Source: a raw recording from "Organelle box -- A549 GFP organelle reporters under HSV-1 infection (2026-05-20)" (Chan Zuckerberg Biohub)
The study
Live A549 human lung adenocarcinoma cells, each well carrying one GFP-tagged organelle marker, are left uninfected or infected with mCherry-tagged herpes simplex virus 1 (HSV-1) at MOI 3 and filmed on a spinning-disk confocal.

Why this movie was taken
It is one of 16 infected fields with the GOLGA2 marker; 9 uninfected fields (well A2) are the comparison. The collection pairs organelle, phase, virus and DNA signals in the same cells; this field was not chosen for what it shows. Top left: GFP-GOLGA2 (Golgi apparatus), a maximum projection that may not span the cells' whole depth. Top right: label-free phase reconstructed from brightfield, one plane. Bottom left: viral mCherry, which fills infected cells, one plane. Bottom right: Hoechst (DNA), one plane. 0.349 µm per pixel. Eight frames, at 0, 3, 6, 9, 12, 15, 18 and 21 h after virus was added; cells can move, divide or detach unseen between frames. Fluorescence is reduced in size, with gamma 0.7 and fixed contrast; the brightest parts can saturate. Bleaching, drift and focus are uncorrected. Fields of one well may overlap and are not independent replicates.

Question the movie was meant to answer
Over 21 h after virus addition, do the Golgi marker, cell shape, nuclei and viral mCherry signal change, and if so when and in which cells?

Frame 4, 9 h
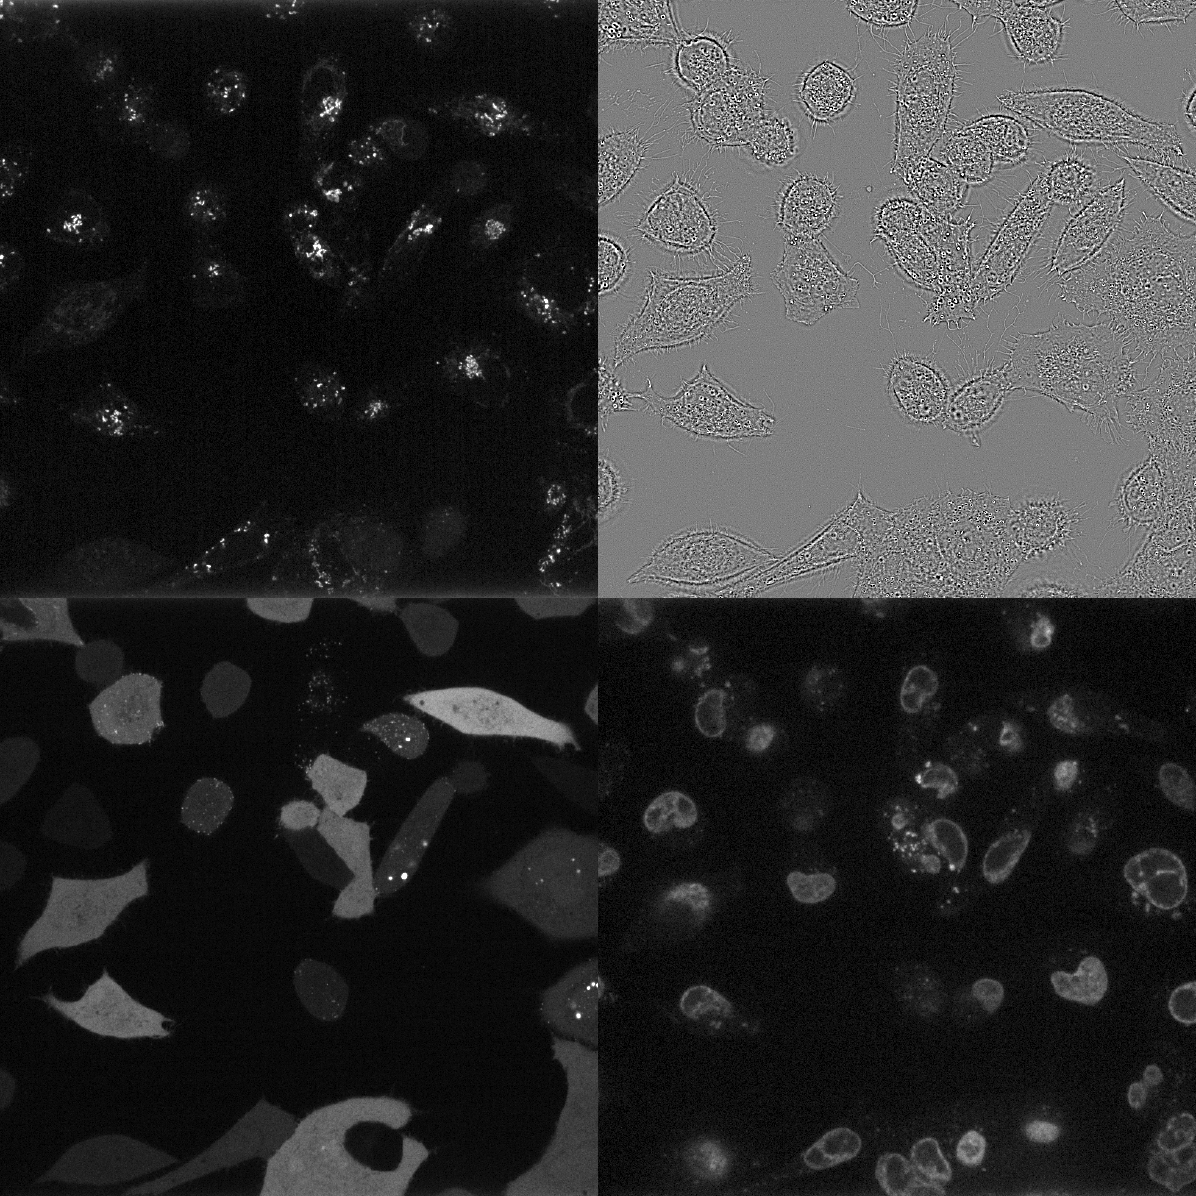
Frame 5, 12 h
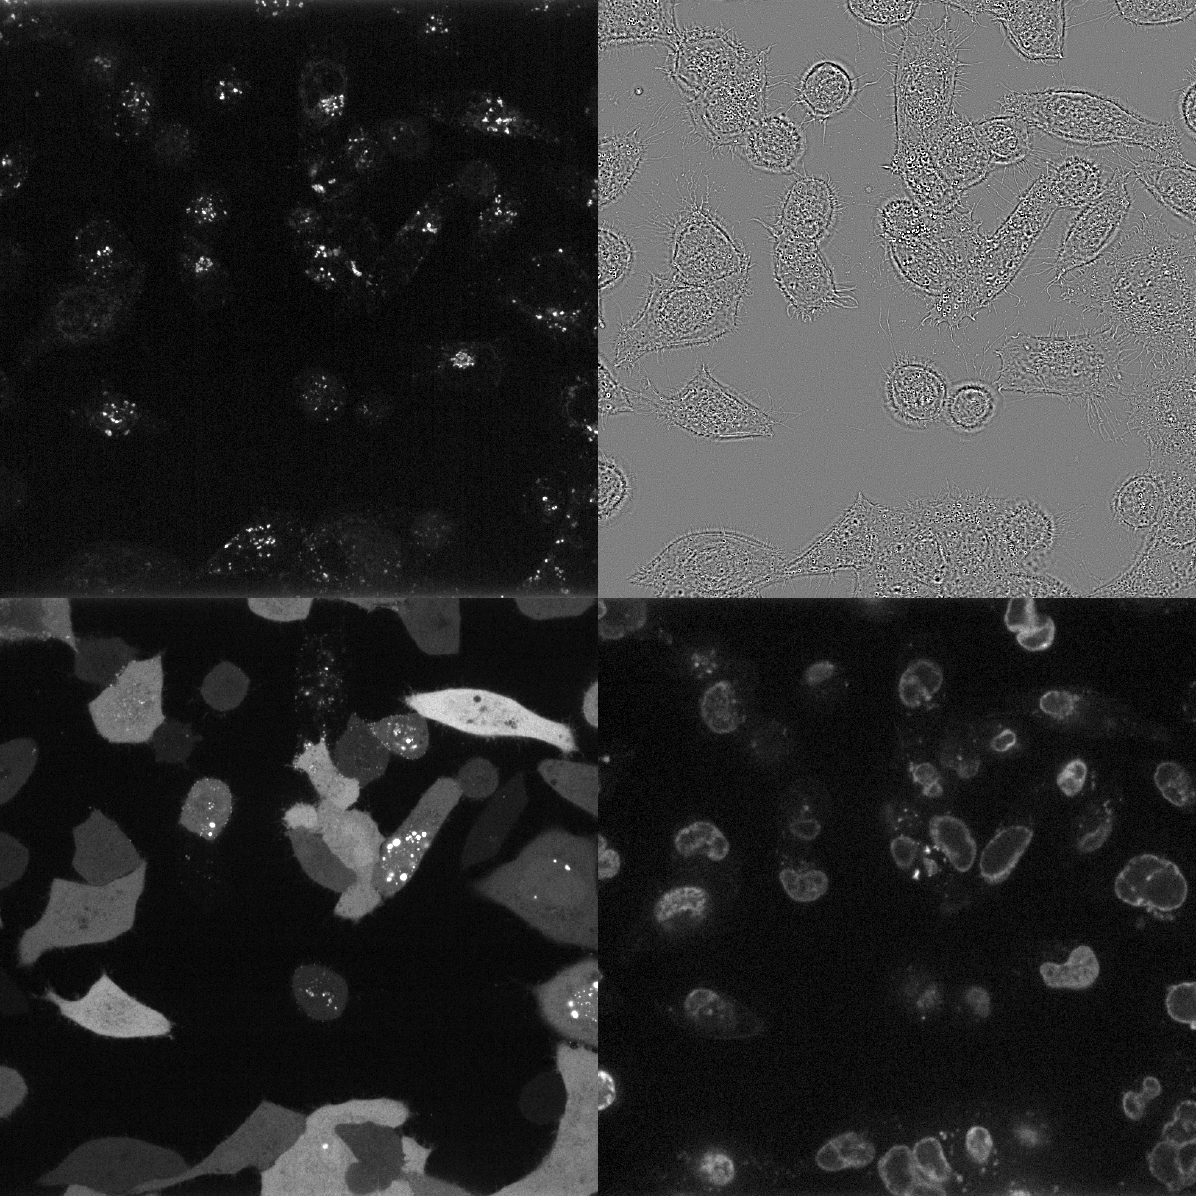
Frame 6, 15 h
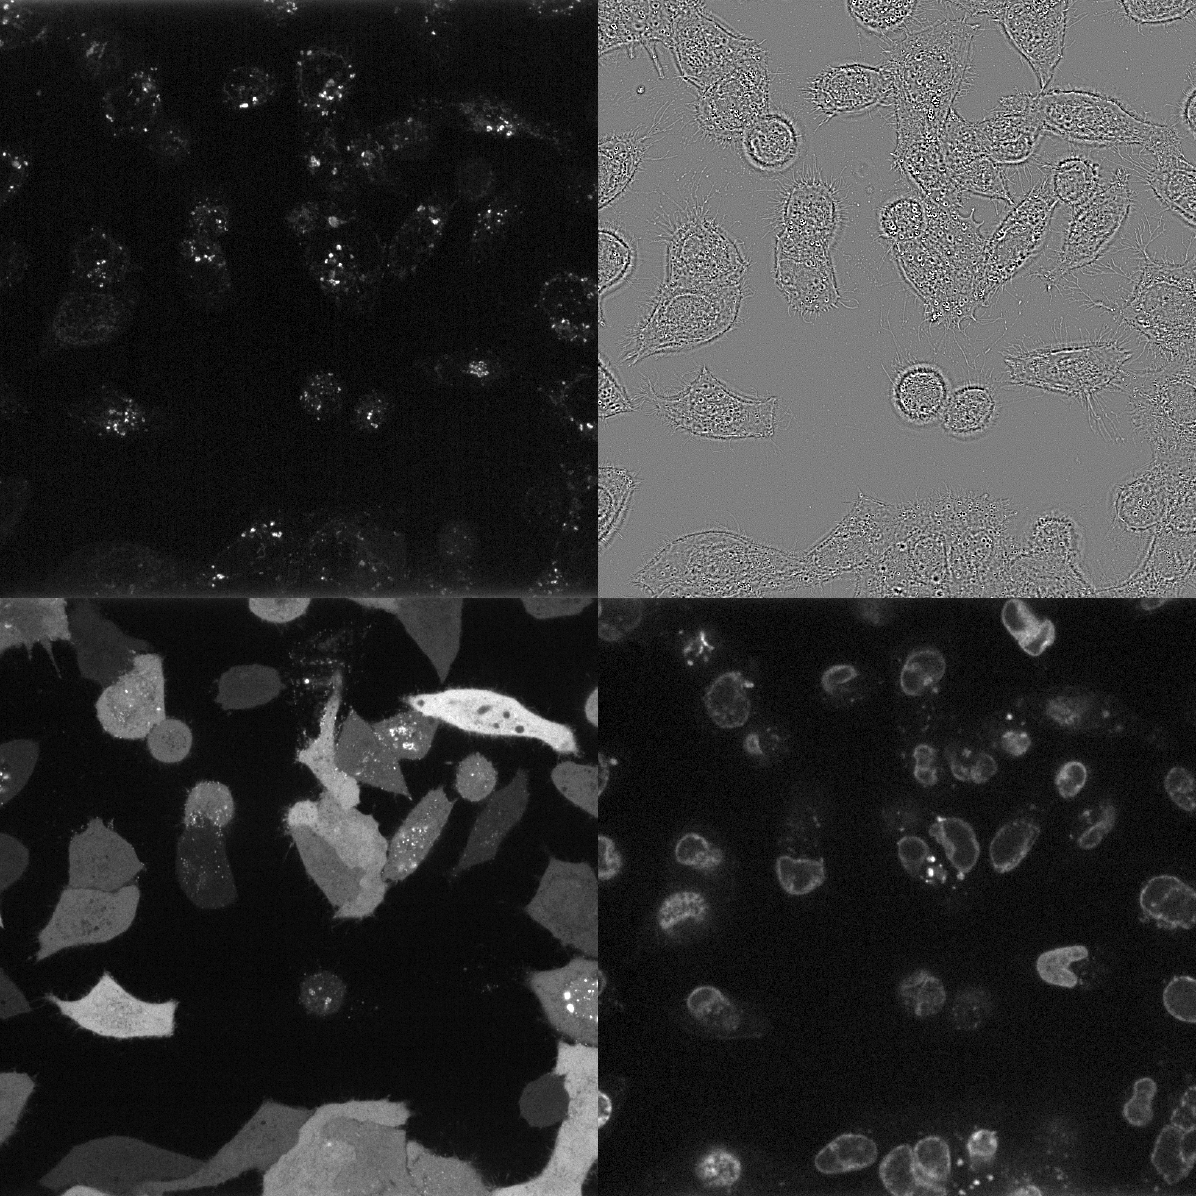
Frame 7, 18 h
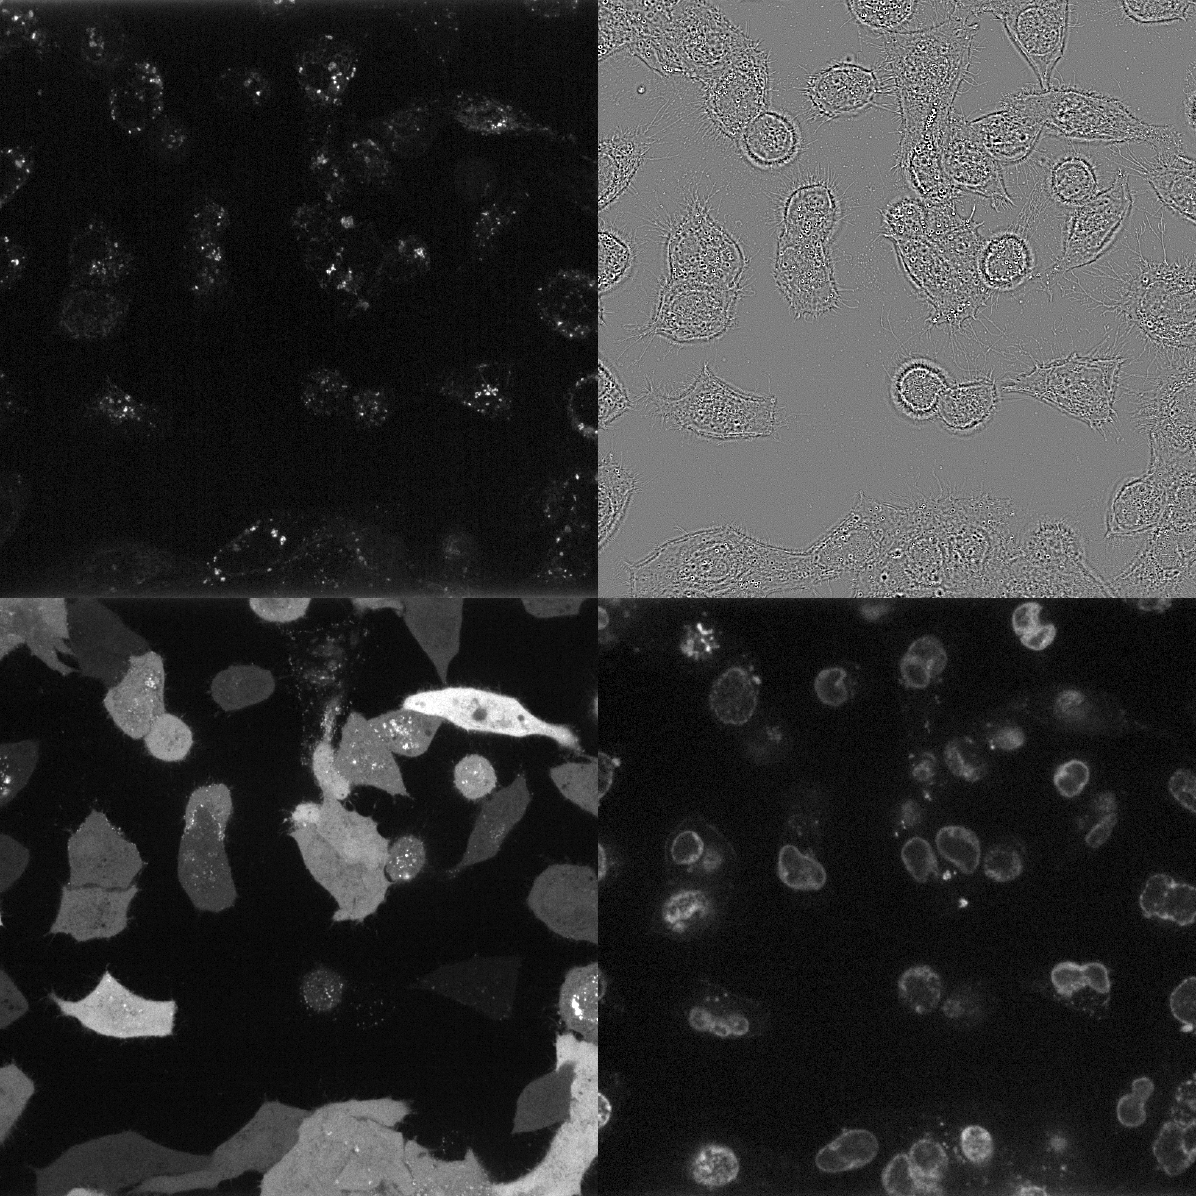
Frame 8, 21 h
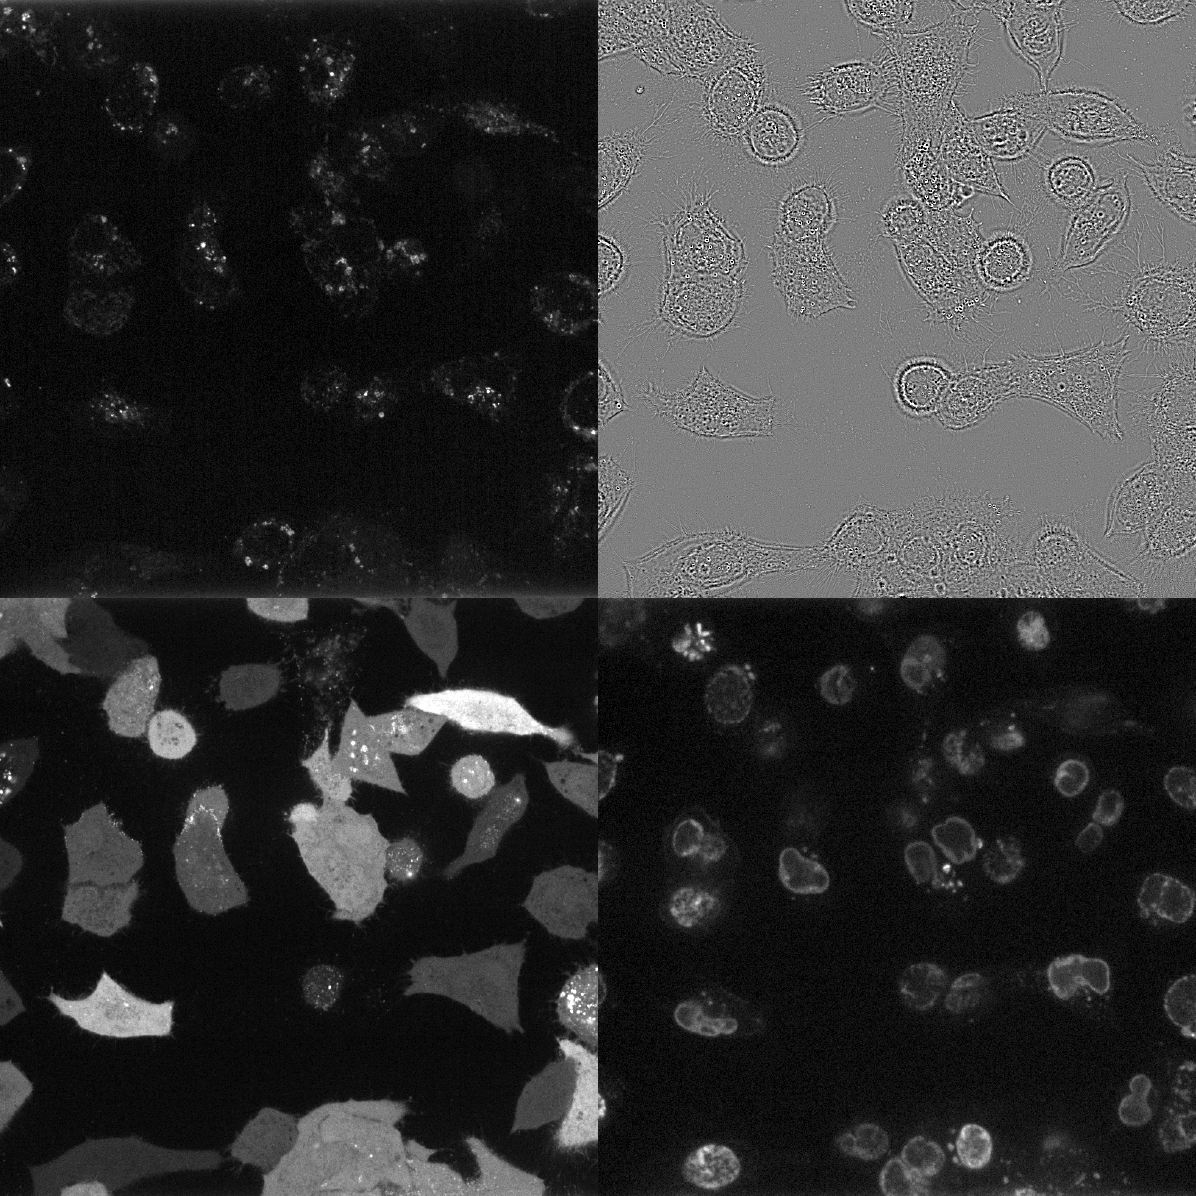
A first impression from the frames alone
Cells with virus-like nuclear or Golgi changes and mCherry puncta but no even cytoplasmic mCherry fill. The tall cell has a hollow, compartmented nucleus by 9 h and its GOLGA2 cluster splits by 15 h. Its mCherry stays as puncta plus a patchy haze to 21 h, while neighbours fill evenly. The small gap partner seems to be a weaker second example, with a few faint puncta at 15-18 h and no fill, although its nuclear state is less clear. From other work, a chromatin rim suggests replication compartments. Inference: either replication proceeds with little reporter (a reporter-loss variant, weak expression or poor translation), or the puncta are acquired material and the nuclear change has another cause. If replication is real, the reporter undercounts infected cells.

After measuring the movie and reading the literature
Infected-looking cells with dotted, not filled, viral reporter
Two cells in one herpesvirus-treated well developed the hollow nuclei typical of infection, yet their red viral reporter showed as dots and a faint patchy haze up to 21 hours, while most measured neighbours filled evenly with red; why is untested.

The tests that would settle this could not be run: no viral-protein stain, no mCherry z-stack, no sequence of the stock. What follows about cause is inference.

HSV-1 pushes host chromatin to the nuclear rim and breaks up the Golgi. The question is whether some cells show this without the even viral mCherry fill seen in most cells of this well.

Two distinct cells do, in four overlapping infected fields of one well (3 of 93 nucleus detections at 15 h, one cell being imaged twice). The tall cell has an even nucleus at 0-3 h, two hollow compartments by 9 h and a scattered Golgi by 15 h. Its mCherry is at background until 6 h, then forms 21-43 puncta with a rising patchy haze: nuclear level 62 above background at 21 h against a median of 220 in filled cells, and CV 0.5-1.1 against a median of 0.11. The partner cell is not confirmed. The second case is in B_2_10, and B_2_5 recorded that same cell with the same dots. Two uninfected fields show neither hollow nuclei nor visible mCherry.

Could processing make this? mCherry is one plane, not a projection or average, and the repeat acquisition excludes noise. Gamma 0.7 exaggerates dim haze, so levels were linearised. One plane can put dots above or below the nucleus over it, and can miss fill elsewhere, though nucleus and dots are sharp.

The first reader did not note where the dots sit: many overlie hollow compartments, others line the cell edge. Enrichment over Hoechst-poor nucleus beats rotated controls in 6 of 9 cell-frames and fails in 3; in the tall cell at 21 h foci are even sparser there than over chromatin. Foci over nuclei occur in about a fifth of filled cells, without Hoechst-poor preference at 15 h (48 of 96). By 21 h the tall cell's nuclear signal is mostly haze. And two other dim, many-focus cells at 15 h were filled by 21 h, so the state can be a stage.

I therefore think both cells are infected and make little mCherry, part of it in dots (about 60%): weak or delayed output (35%) or a reporter variant (25%). Uptake from neighbours in a cell with reporter-negative virus stays a serious rival (30%).

The record gives no construct and no paper. The nearest paper opened, PMC3432071, shows nuclear foci of tagged VP26; what is left as new is two cells lacking even fill in a cell-filling reporter infection. A threshold on even fill would miss these two; how often this happens elsewhere is unknown.

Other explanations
1. Acquired mCherry (debris, vesicles or virions from bright neighbours) in a cell infected by reporter-negative virus, ~30%. For: both cells touch bright cells, dots begin as neighbours fill, dots at the edge, some unfilled cells carry a few dots. Against: nuclear haze brighter than surroundings and Hoechst-poor enrichment in 6 of 9 cell-frames. Needs a z-stack.
2. Weak or delayed expression of the same reporter, ~35% (part of the best explanation). For: haze rises with time; 2 of 4 dim many-focus cells filled by 21 h. Against: these two cells were far more uneven at 15 h (CV 1.12 and 1.66) than the two that later filled (0.30 and 0.20).
3. Minority reporter variant or mixed stock, ~25% (other part). For: dotted nuclear and edge pattern resembles tagged virion proteins. Against: record names one reporter that fills cells; no stock data.
4. Focal plane hiding an even fill, ~5%. Against: nucleus and dots are sharp and neighbours fill in the same plane; the Hoechst and mCherry slices are not documented as the same z.
5. Leakage from a dying cell, or non-viral hollow nucleus, ~5%. Against: no earlier fill, expanding nucleus, none in two uninfected fields.

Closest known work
Nearest opened: PMC3432071 (passages): HSV-1 with fluorescent VP26 capsid protein; nuclear aggregates that depend on tag, cell type and stage; marginated chromatin. Same: bright nuclear foci in infected cells. Differs: deliberate capsid tag, no comparison with a cell-filling reporter. Left as new: only that 2 cells in a cell-filling reporter infection show dots and haze instead of even fill.
PMC3116869 (not opened; abstract opening): pseudorabies virus, nuclear VP26-mRFP from one strain and cell-filling dTomato from another. Differs: designed mixture.
PMC10883806 (opened): HSV-1 particles accumulate at cell periphery and contacts. A possible reason for edge dots; labelled particles by design.
PMC12716837 (opened): eYFP-VP26/gM-mCherry HSV-1, particles in nucleus and cytoplasm; different aim.
PMC9241892 (opened): mRFP-VP26 HSV-1; stocks checked by plaque fluorescence; no such cells in the passages read.
PMC6546242 (opened): replication compartments keep separate genome territories.
PMC5378911, PMC6832731 (not opened): chromatin margination. PMC6570482 (not opened): cell-to-cell heterogeneity in HSV-1 infection.

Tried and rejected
- Core-to-rim Hoechst ratio in the tall cell (1.15-1.40) did not capture the plainly visible compartments, because the bridge and blur raise the core; not used.
- Hollowness cut-off of 0.45 missed clearly hollow nuclei; only distributions used. The tall cell itself was not in that printed list; its hollow nucleus is judged by eye.
- Golgi overlap: judged by eye only; GFP is a projection and mCherry one plane, so it cannot be settled.
- Focus enrichment in filled cells: none at 15 h, some at 21 h.
- A check returned nothing; rerun for 15 and 21 h as a check.
- B_2_15 nucleus near x 211, y 458 has almost no mCherry and low hollowness (0.55-0.62, 12-21 h): possibly reporter-negative, not examined closely.
- Tall cell at 15 h: a bright neighbour process overlaps the nucleus and dots form horizontal rows of unknown cause; that frame is unreliable.

